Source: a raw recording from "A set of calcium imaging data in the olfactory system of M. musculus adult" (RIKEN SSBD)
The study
In vivo two-photon GCaMP imaging of sensory neurons, their axon terminals in glomeruli, and mitral/tufted cells, comparing activity during nasal airflow and during odors at several dilutions.

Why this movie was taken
It is one trial of a concentration series with acetophenone, guaiacol and blank trials; it was not chosen for what it shows and may be uneventful. A living, tracheotomized mouse is given artificial sniffing, one cycle per 0.6 s (inferred). GCaMP3 (brighter when calcium rises) is in mitral/tufted cells, probably dendrites in glomeruli (inferred). Odor: guaiacol 1:8100, read from the file label. Stimulus times are not recorded; onset near 55 s is inferred from other sampled trials. Both panels show the same 505 x 24 µm strip. Top: fluorescence in gray. Bottom: dF/F against the mean of 48-53 s; black no change, red +30%, yellow +80%, white +150% or more, blue -25%, cyan -50%. 198 frames, 0.111 s apart, each the mean of 3 scans, cover 48.0-69.8 s of a 73 s recording. There is no motion or bleaching correction, so movement or drift can look like signal; detector offset is not subtracted.

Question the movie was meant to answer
Does calcium signal in the strip change around the inferred time of this guaiacol dilution, and if so where, when and in which direction?

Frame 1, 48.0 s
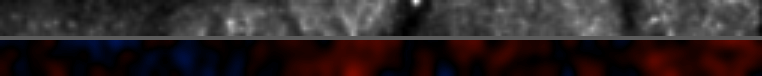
Mitral and tufted cells, the olfactory bulb's output neurons, each send a primary dendrite into a glomerulus, where it branches into a tuft and receives glutamate from sensory axons that share one odorant receptor. Depolarization opens calcium channels in the tuft, and GCaMP3 reports the rise. Periglomerular and short-axon cells inhibit these tufts, so in other bulb recordings an odor can excite some glomeruli and suppress others. Airflow also drives many sensory neurons mechanically; other work found airflow responses in the axons of about half of all glomeruli [PMC13116878]. Artificial sniffing alone can therefore impose a rhythm. The trial asks whether dilute guaiacol adds to or subtracts from that background.

The strip probably crosses several glomeruli: the dendrites form broad, mottled territories of GCaMP3 signal, separated by dark gaps that could be blood vessels or the unlabelled borders between glomeruli. At 48 s, well before the inferred odor onset, the tufts are near baseline. Calcium signal averages 2-6% above the reference mean in the territories beside and beyond the gaps, and lies at its mean in the dim territory at the far end and in the territory next to it. No spot exceeds about 15%, so the departures could be one phase of sniff-driven activity, spontaneous firing, slight movement or photon noise; one frame cannot separate these.

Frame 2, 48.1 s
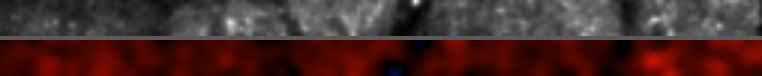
The tufts across almost the whole strip now carry more calcium signal than a tenth of a second ago, well before the inferred odor onset. The dim end territory goes from its reference mean to about 10% above it, its neighbour and the two territories beside the wide gap reach 8-10%, and the tufts beyond the far gap reach about 13%, with patches near 25%. A rise shared by neighbouring territories would fit one sniff: airflow depolarizes many kinds of sensory neuron together, their axons release glutamate in many glomeruli at once, and the tufts admit calcium. GCaMP3 can begin to brighten this fast.

The wide gap between territories stays near baseline, which suits a signal from the dendrites but does not prove it, because unsubtracted detector offset would also mute any change there. A small shift in focus as the brain pulses, or a brief fluctuation in illumination, could also brighten all tufts together. Sniff drive predicts that the rise falls away and returns about every 0.6 s, or five to six frames.

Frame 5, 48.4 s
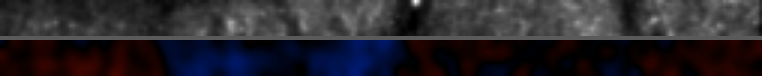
The tufts lose calcium signal after the shared rise, but each territory does so on its own schedule. The territory beside the wide gap falls first, halving to about 5% at 48.2 s, passing baseline by 48.3 s and reaching about 6% below it by 48.4 s. Its neighbour toward the dim end holds near 9% at 48.2 s and 4% at 48.3 s, then drops about 5% below baseline in the last step. The dim end territory is still at its peak of about 12% at 48.2 s and remains slightly above its mean, while the tufts beyond the wide gap settle near baseline.

The decline changes sharply at territory borders, as expected if each glomerulus follows its own receptor input and local inhibition; in other bulb recordings, glomeruli differ in sniff phase. This weakens a uniform illumination change, and the dendritic texture stays in place, though a small focus shift remains possible. Because the reference averages many cycles, the dip is probably a sniff-cycle trough and need not mean active inhibition. The rise must still recur to establish a rhythm.

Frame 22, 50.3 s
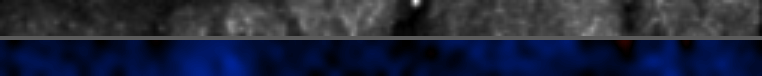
The tufts are cycling with a rhythm that fits the artificial sniff, about 5 s before the inferred odor onset. Calcium signal rises near 48.8, 49.3 and 50.0 s and falls below the reference near 49.1, 49.7 and 50.3 s, giving the recurrence of about 0.6 s that the sniff idea predicted. Airflow probably drives sensory axons in each cycle, with calcium clearance and local inhibition shaping the fall.

Glomeruli differ in how strongly they follow. The territory bordering the dim end and the tufts beside the wide gap swing most and about equally, from roughly 10% above to 7-10% below their means; the others mostly move by about half as much. At 48.8 s nearly all tufts rise, but by 50.0 s the rise is clear mainly in those two territories between the dim end and the wide gap, while the far-end tufts are slightly low. Those tufts may be in a different phase, or their responses may vary between cycles. At 50.3 s almost all share a trough, so low signal here is background, not odor suppression. Breathing movement at a similar rate remains possible.

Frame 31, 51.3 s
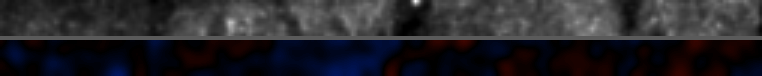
The tufts go through one more sniff-like cycle and start another, with troughs shared by nearly all territories at 50.3 and 50.9 s, again 0.6 s apart. The order within the cycle also repeats. Tufts beside the wide gap, on its dim-end side, gain calcium first at 50.4 s and are slipping below their mean by 50.7 s, when the dim end and its neighbour are raised. After the 51.1 s rise, the tufts beside the gap are again first to drop below baseline, while their neighbour stays near it. A repeated lead suggests that each glomerulus has its own sniff phase, probably set by when its receptor axons fire and how strongly local interneurons curb them; a simple brightness fluctuation would not do this, though tilting tissue could.

The far-end tufts stay about 5% low through 50.9 s, then climb to about 6% above their mean at 51.1 s. This favours cycle-to-cycle variability over a fixed phase difference, and sets a background that any guaiacol response must exceed.

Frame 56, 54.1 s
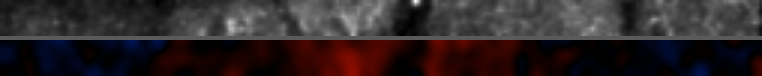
The tufts keep following the sniff-like rhythm up to the edge of the inferred odor window, with no clear guaiacol response yet. All territories fall below their means at 52.6 and 53.2 s, one cycle apart, by 5-9% in the stronger followers and 2-6% elsewhere; the 51.8 s rise is shared by all but the dim end and stays near 4%.

The tufts beside the wide gap, on its dim-end side, again lead: they gain calcium at 52.2 s while most neighbours are low, and drop first at 51.3 s. Their 54.1 s rise falls at a similar early phase, which explains why the dim end and the far end are still slightly low. It averages about 10%, the same as the tallest earlier sniff peaks, so it adds nothing to the airflow background.

Its peak, near 18%, lies along the same bright streak as at 52.2 s, perhaps a strongly driven dendritic branch, though tissue movement across that streak could contribute. Odor drive should instead exceed this range and outlast several sniffs.

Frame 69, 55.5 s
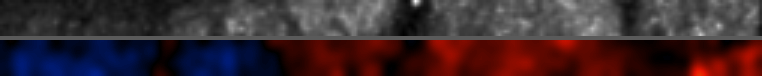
The tufts depart from their background rhythm within the inferred odor window, the first sign in this movie of a possible guaiacol response. The sniff cycle is intact until then, with shared troughs near 54.5 and 55.1 s. At 55.3-55.4 s the tufts beside the wide gap lead again, but reach 17-18%, well above their previous ceiling of about 10%. The outer far-end tufts rise with them to 12-15% and stay near 13% at 55.5 s, with small spots near 35% that could be dendritic branches; the far-end tufts next to the far gap have hardly moved, so the two parts may receive different drive.

Tufts between the gaps follow at 55.5 s, reaching about 13% when their pre-odor peaks were mostly 5-6%. Guaiacol is probably adding receptor drive to several glomeruli within one or two sniffs.

The dim end and its neighbour are about 5% low at 55.5 s, having been raised at 54.9 s. This need not mean inhibition: the blank trial of this series shows the same dip at the same time, probably from a change in airflow when the odor valve switches. A focus shift could mimic the rises, although the gaps stay in place. Persistence over several sniffs is the test.

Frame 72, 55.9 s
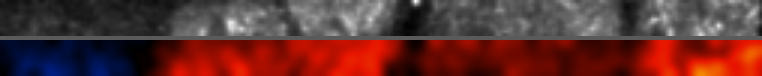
The tufts enter a second strong sniff-like cycle within the inferred odor window, strengthening the case for added guaiacol drive in selected glomeruli. At 55.6 s, about when the next shared trough is due, the tufts beyond the wide gap and the outer far-end patches stay about 9% above their means, unlike in earlier troughs. The far-end tufts then climb to about 29% on average by 55.9 s, with patches near 55-60%, and the part next to the far gap now joins in. Overlapping receptor drive, or slow GCaMP3 decay after a larger calcium load, could hold up the trough.

The dim end's neighbour reverses from about 7% below baseline at 55.6 s to 21% above it, twice its earlier ceiling, so its 55.5 s dip was a sniff trough and it too is now boosted. It rises almost together with the tufts beside the gap, which reach 27%, so their usual lead has shrunk. The dim end alone stays about 5% low, little different from the blank trial, so no inhibition need be invoked. The sharp border between these two argues against a uniform brightness change, though focus shift remains possible.

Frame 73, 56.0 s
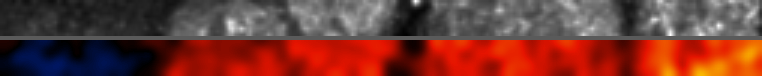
The tufts between the wide and far gaps join the second strong cycle, so the probable guaiacol-boosted drive now spans all four brighter territories, but on staggered schedules. Within about 0.1 s these tufts go from roughly 13% to 27% above their mean, while the dim end's neighbour stays near 20% and the tufts beside the wide gap hold near 28%. Receptor axons feeding these glomeruli probably fire at slightly different moments in the sniff, or local inhibition delays some tufts more than others. The gaining dendrites keep their bright points and dark streak in place, which argues against sideways movement but not a focus change.

The far-end tufts spread their strong signal to more patches, averaging about 41% with spots near 70%, still the largest response. The dim end stays only about 4% below its mean. The blank trial of this series shows a similar small dip with airflow alone, so the dim end is better read as not yet driven than as inhibited.

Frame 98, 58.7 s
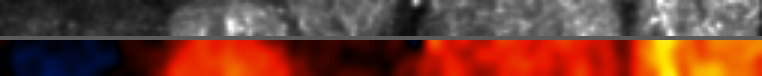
The tufts now pass the persistence test: over about four sniffs, guaiacol seems to keep adding drive to selected glomeruli while every response still rides on the sniff. Far-end tufts build cycle by cycle, with peaks growing from 55% at 56.6 s to about 80% at 57.8-58.4 s and troughs from 22% to about 50%. Tufts between the gaps reach a plateau sooner, swinging between about 30% and 50% in each cycle. The dim end's neighbour also builds, from peaks near 32% and troughs near 10% to 44% and 20%. A blank trial in the same series shows none of these gains.

Tufts beside the wide gap do the opposite: they too were boosted, with peaks near 30% for two cycles, but these shrink to 18% by 58.3 s while their troughs return to baseline. Their receptor axons may adapt, or local inhibition may catch up.

The timing within the sniff has changed as well. The dim end's neighbour now peaks with or just ahead of the tufts beside the gap, the far-end tufts follow by nearly 0.1 s, and those between the gaps by about 0.15 s. Odor drive probably adds a later phase to these glomeruli, although larger calcium loads could also delay the peak. The dim end stays within about 5% of its mean, as in the blank, so inhibition there is not shown.

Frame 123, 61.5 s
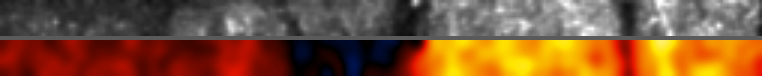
The guaiacol-linked response stays strong about 6 s after the inferred onset, but the glomeruli now follow separate courses. Far-end tufts peak first at 59.0 s, near 100%, then at 91-93% in each of the next three sniffs with troughs near 60%, while their brightest dendritic streak reaches 150% or more; by 61.4 s the peak is down to about 75%. The dim end's neighbour swings between about 20% and 47% until 60.1 s, and its peaks then shrink to 36% by 61.3 s. Tufts beside the wide gap fade further, from peaks of about 15% to 8%, with troughs slightly below their mean. Receptor adaptation or growing inhibition could explain these declines.

Tufts between the gaps lag the neighbour by about a third of a cycle, so at 59.2 s one is high while the other is low. Their peaks sag from 58% to 38% by 60.8 s, then jump from 32% at 61.2 s to 67% at 61.5 s, their largest response so far. Their tufts had therefore kept the capacity for a strong response; a timing change in odor or airflow, or release from inhibition, could free it.

The dim end leaves its baseline for the first time, cycling upward to about 16%.

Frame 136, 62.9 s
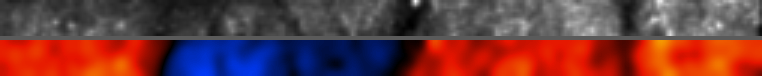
The glomeruli are reversing roles about 6-8 s after the inferred odor onset, probably because the odor pulse has just ended. In the other trials of this series, signals also change abruptly near 61.5-62 s, and even the blank's small airflow shift reverses then. The dim end's neighbour loses its odor-linked excitation: calcium signal falls from about 16% above its mean to baseline within 0.2 s, then more slowly to 16-18% below. It stays low from 62.1 to 62.9 s, longer than one sniff cycle, so a single sniff trough is an unlikely explanation. Loss of receptor drive with lingering inhibition would fit, as could sensory axons that stay adapted after the odor and release less glutamate; in other bulb recordings, suppressed calcium in these cells usually accompanies suppressed glutamate input [PMC8059884].

Across a sharp border, the dim-end tufts climb the other way, to about 43%, their strongest response noted so far. This could be delayed excitation or release from inhibition as the odor leaves. Their bright points stay in place, making sideways movement unlikely, though slow focus drift remains possible.

Tufts between the gaps decline from 67% to about 28%, so their surge was brief. Far-end tufts fluctuate and ease to about 40%.

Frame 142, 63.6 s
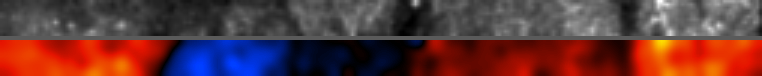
The sniff rhythm persists, but the glomeruli keep their separate slow states about 8 s after the inferred odor onset. Tufts beside the wide gap rise almost to baseline at 63.0-63.2 s, fall about 11% below their mean by 63.4-63.5 s, and return near baseline at 63.6 s, again about 0.6 s apart. The airflow drive has therefore not stopped, so a general loss of it would not explain the neighbour's low signal. These peaks only reach baseline, whereas before odor they reached about 10%, suggesting local inhibition or adapted receptor axons.

The dim end's neighbour stays 13-19% low across the whole cycle with only a weak ripple, which favours sustained suppression. The dim end holds at 33-40%, and far-end tufts remain near 40%, with their brightest streak higher still, so excitation outlasts the sniff here. Slow focus drift could contribute to these plateaus, but a blank trial of the series holds its baseline at this stage.

Tufts between the gaps fall from about 28% to 15%, probably waning drive plus a sniff trough.

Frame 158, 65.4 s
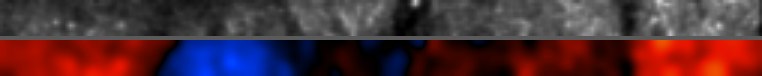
The excited glomeruli are losing their extra drive in steps set by the sniff, about 10 s after the inferred odor onset. Tufts between the gaps show this best: calcium signal peaks near 63.9, 64.5 and 65.0 s, but successive peaks shrink from 25% to 17%, and the troughs from about 15% to 8%. The 63.6 s fall was therefore waning drive plus a trough, as suggested. Dim-end tufts follow in similar phase, easing from about 39% to 20%. Far-end tufts begin nearly opposite to both, high near 63.6 and 64.2 s, then flatten to about 30%.

Odor washout, receptor adaptation or local inhibition could each cause this decline; the opposed phases argue against a uniform brightness change.

The dim end's neighbour stays 12-19% low with only a small ripple at the sniff rate, less than half its pre-odor swing, so its suppression is not fading along with the excitation. Lingering inhibition or adapted receptor axons are likely, though slow focus drift or bleaching could hold it down. Tufts beside the wide gap regain small sniff peaks of 5-7% at 64.3-64.4 and 64.9 s, after peaks that only reached baseline.

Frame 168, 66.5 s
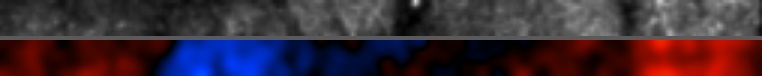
The dim-end tufts lose most of their extra drive over two sniffs, about 11 s after the inferred odor onset, as the bulb drifts back toward its airflow background. Their calcium signal first rebounds to about 32% at 65.6-65.7 s, but the next peak reaches only 20%, and the troughs fall from 16% at 65.9 s to 8% at 66.5 s. Tufts between the gaps end near baseline, and far-end tufts ease from about 35% to 21%, the slowest to recover so far. Odor washout would fit, with each glomerulus's receptor affinity probably setting how long its drive lasts.

Tufts beside the wide gap strengthen their sniff response, with peaks growing from about 6% at 65.5 s to 10% at 66.1 s, their pre-odor size, and they fall before the dim end at 65.7 s, keeping their early phase.

The dim end's neighbour stays suppressed but ripples between about 10% and 18% below its mean. Sniff input probably still reaches it under lingering inhibition or weakened receptor drive, although slow focus drift could lower its baseline.

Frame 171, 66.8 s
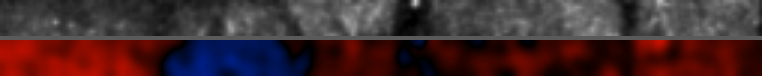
The glomeruli pass through one sniff-like cycle in nearly their pre-odor order, so the airflow rhythm is re-emerging as the probable guaiacol drive fades. Tufts beside the wide gap lead again: calcium signal goes from just below their mean to about 11% above it by 66.7 s, then slips to 7% while the dim-end tufts are still climbing from 8% to 18%. The early glomerulus's receptor axons probably fire sooner in the sniff, or its interneurons cut the response short sooner.

The dim end nearly matches its previous peak, so its decline has paused for at least one cycle. Far-end tufts instead fall from about 20% to 11%, probably through waning drive.

The dim end's neighbour recovers from about 18% to 8% below its mean, slightly above the top of its earlier ripple. Sniff input still reaches it, but this rise alone does not show that its lingering suppression is lifting; slow focus drift could also keep its baseline low.

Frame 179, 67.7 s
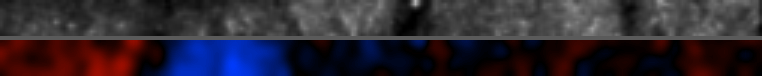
The far-end tufts return close to their airflow background, about 12 s after the inferred onset, and by now have fallen below the dim end. Calcium signal still reaches about 15% near 67.1 s, when most other tufts are low, but one cycle later it is only about 3%, so the guaiacol drive is weak there and the tufts no longer follow each sniff reliably. The dim end still cycles between about 9% and 17%.

Tufts beside the wide gap keep their early lead, gaining about 12% by 67.4 s and falling below baseline at 67.6 s, while the dim end stays raised.

The dim end's neighbour has troughs of about 17% below its mean at 67.1 and 67.7 s, against about 8% below before odor, and its peak reaches only 8% below, where it once averaged 6% above. Both ends of the cycle are thus lowered, the peaks more than the troughs, so the sniff swing is also smaller. Lingering inhibition or adapted receptor axons could do this. Focus drift or bleaching cannot be excluded within this trial, but a blank trial of the series keeps this territory near its mean at the same time.

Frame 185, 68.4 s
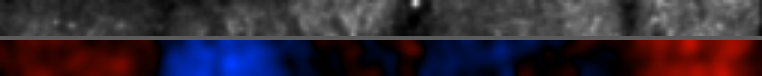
The far-end tufts show that their recovery is uneven: calcium signal builds from about 2% to 15% by 68.4 s, in two steps. It first climbs to 10-11% together with the dim end near 68.0 s, then rises again when most other territories are low. This peak matches the one two cycles earlier, so the weak cycle between them was probably sniff-to-sniff variation. About 15% barely exceeds their pre-odor range, so airflow with a little residual drive could account for it.

The other glomeruli keep their order. Tufts beside the wide gap peak first, near 13% at 67.9 s, and are back at baseline by 68.1 s, when the dim end is just past its peak. The dim end reaches about 22%, slightly above its last few peaks, then drops to about 7%; residual odor drive or ordinary variability would both fit.

The dim end's neighbour again ripples only between about 7% and 16% below its mean, so its sniff peaks remain curbed, with lingering inhibition or adapted receptor input still the likeliest causes.

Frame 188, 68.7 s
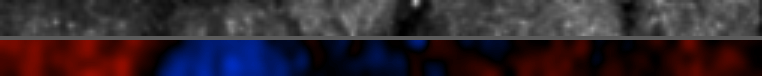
The tufts run through one more sniff-like cycle in their usual order, with nothing to suggest renewed guaiacol drive about 13 s after the inferred onset. Tufts beside the wide gap lead again: calcium signal rises from about baseline to 9% at 68.5 s, 0.6 s after their last peak, and is just below their mean by 68.7 s. The dim end follows, reaching about 14% at 68.6 s, so its earlier 22% peak was probably sniff-to-sniff variation rather than renewed odor drive. Tufts between the gaps climb more slowly, from slightly below their mean to about 3% above it.

Far-end tufts fall from about 15% to 5% while these others rise, which a uniform brightness change would not produce.

The dim end's neighbour lifts only to about 7% below its mean before dipping again. Sniff input still reaches it, but its peaks remain curbed, probably by lingering inhibition or adapted receptor axons.

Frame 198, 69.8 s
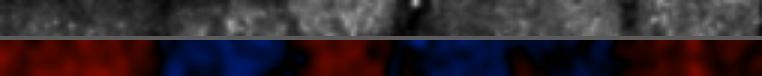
The tufts end the movie in their sniff-driven background, about 14 s after the inferred onset, with one glomerulus still below its old level. Tufts beside the wide gap lead twice more, reaching 12% at 69.1 s and 14% at 69.7 s, after troughs at 68.8 and 69.5 s, so their airflow response is back to at least its pre-odor size. The dim end follows, reaching about 13% at 69.1-69.2 s, falling to 2% by 69.5-69.6 s and recovering to 10%. Far-end tufts stay within 2-7%, with no clear sniff rhythm.

The dim end's neighbour still swings between 17-19% below its mean and 6-8% below, much as in the preceding cycles, so its lowered state is not yet recovering.

Overall, guaiacol probably produced strong, lasting excitation at the far end and between the gaps, brief excitation beside the wide gap, late excitation at the dim end, and excitation then suppression in its neighbour. The blank trial of this series shows only the sniff rhythm with shifts of about 5%, and a stronger guaiacol dose enlarges most of these responses in the same territories, so odor causation is well supported although stimulus times are unrecorded. Single trials cannot settle the mechanism of the suppression.

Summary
Mitral and tufted cells receive glutamate from sensory axons in glomeruli. Calcium enters their dendritic tufts, GCaMP3 reports it, and local interneurons can curb it. Before the inferred odor onset (48-55 s), the tufts cycled every 0.6 s by at most about 10%, probably following airflow; those beside the wide gap peaked before the dim end, its neighbour and the tufts between the gaps. From 55.3 s, far-end tufts gained signal over successive cycles, peaking at 90-100% above their mean at 59.0-60.8 s, with a streak at 150% or more. Tufts between the gaps swung between about 30% and 50%, then surged to 67% at 61.5 s. The dim end's neighbour reached 45-47% near 59-60 s. Tufts beside the wide gap peaked near 30% for two or three sniffs, then waned. Near 61.5 s, probably at odor offset, the neighbour collapsed to 12-19% below its mean and the dim end, flat until about 60 s, rose to 43%. The rhythm persisted while excitation faded. By 69.8 s most tufts were near their airflow background, but the neighbour was still low. Guaiacol probably drove these changes; inhibition and receptor adaptation may have shaped them.

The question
Yes. Calcium signal changes from 55.3 s, at the inferred onset, and again near 61.5 s. The main direction is up: the far end, the tufts between the gaps and the dim end's neighbour rise far beyond the pre-odor swings, as the 58.7 and 61.5 s frames show, while tufts beside the wide gap rise briefly. The dim end rises late (62.9 s). Its neighbour then falls well below its mean, still evident at 66.5 s. In the blank trial the same territories keep the sniff rhythm and shift by only about 5%, and guaiacol 1:100 drives the far end harder and lowers the same neighbour afterward. Acetophenone gives another pattern, strong beside the wide gap and almost nothing at the far end during odor. Odor causation is therefore well supported, though stimulus times are unrecorded and each condition is one trial. Sideways shift stayed under about half a micrometre; focus drift cannot be fully excluded, but the blank shows nothing comparable.

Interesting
1. Guaiacol shifts sniff timing as well as strength. The far-end tufts go from peaking slightly before the tufts beside the wide gap to following them by nearly 0.1 s, the tufts between the gaps lag more, and the dim end's neighbour moves earlier. Guaiacol 1:100 shifts the order similarly; the blank does not. Odor drive may add a different phase to the airflow response, though larger calcium loads could delay peaks and the shifts are near the frame interval. Record airflow with faster imaging, vary sniff rate, and image sensory axons.

2. The dim end's neighbour switches from excitation to a lasting loss: its sniff peaks drop from about 6% above to 8-12% below its mean, and its troughs from 8% to 17% below. The drop recurs at 1:100 and is absent in the blank. Pharmacology elsewhere points to feedforward inhibition [PMC8578712], but glutamate imaging found suppressed input in most such cases [PMC8059884], so adapted axons are also possible. Image glutamate and calcium together here, and block GABA receptors locally.

3. Tufts beside the wide gap follow airflow strongly yet keep little guaiacol response, while the weakly cycling far-end tufts gain most. The gap tufts respond strongly to acetophenone, so they are selective rather than unresponsive. Airflow sensitivity and odor affinity may be independent receptor properties. This is tentative, from a few glomeruli. Map both across many glomeruli, dilutions and flow rates.

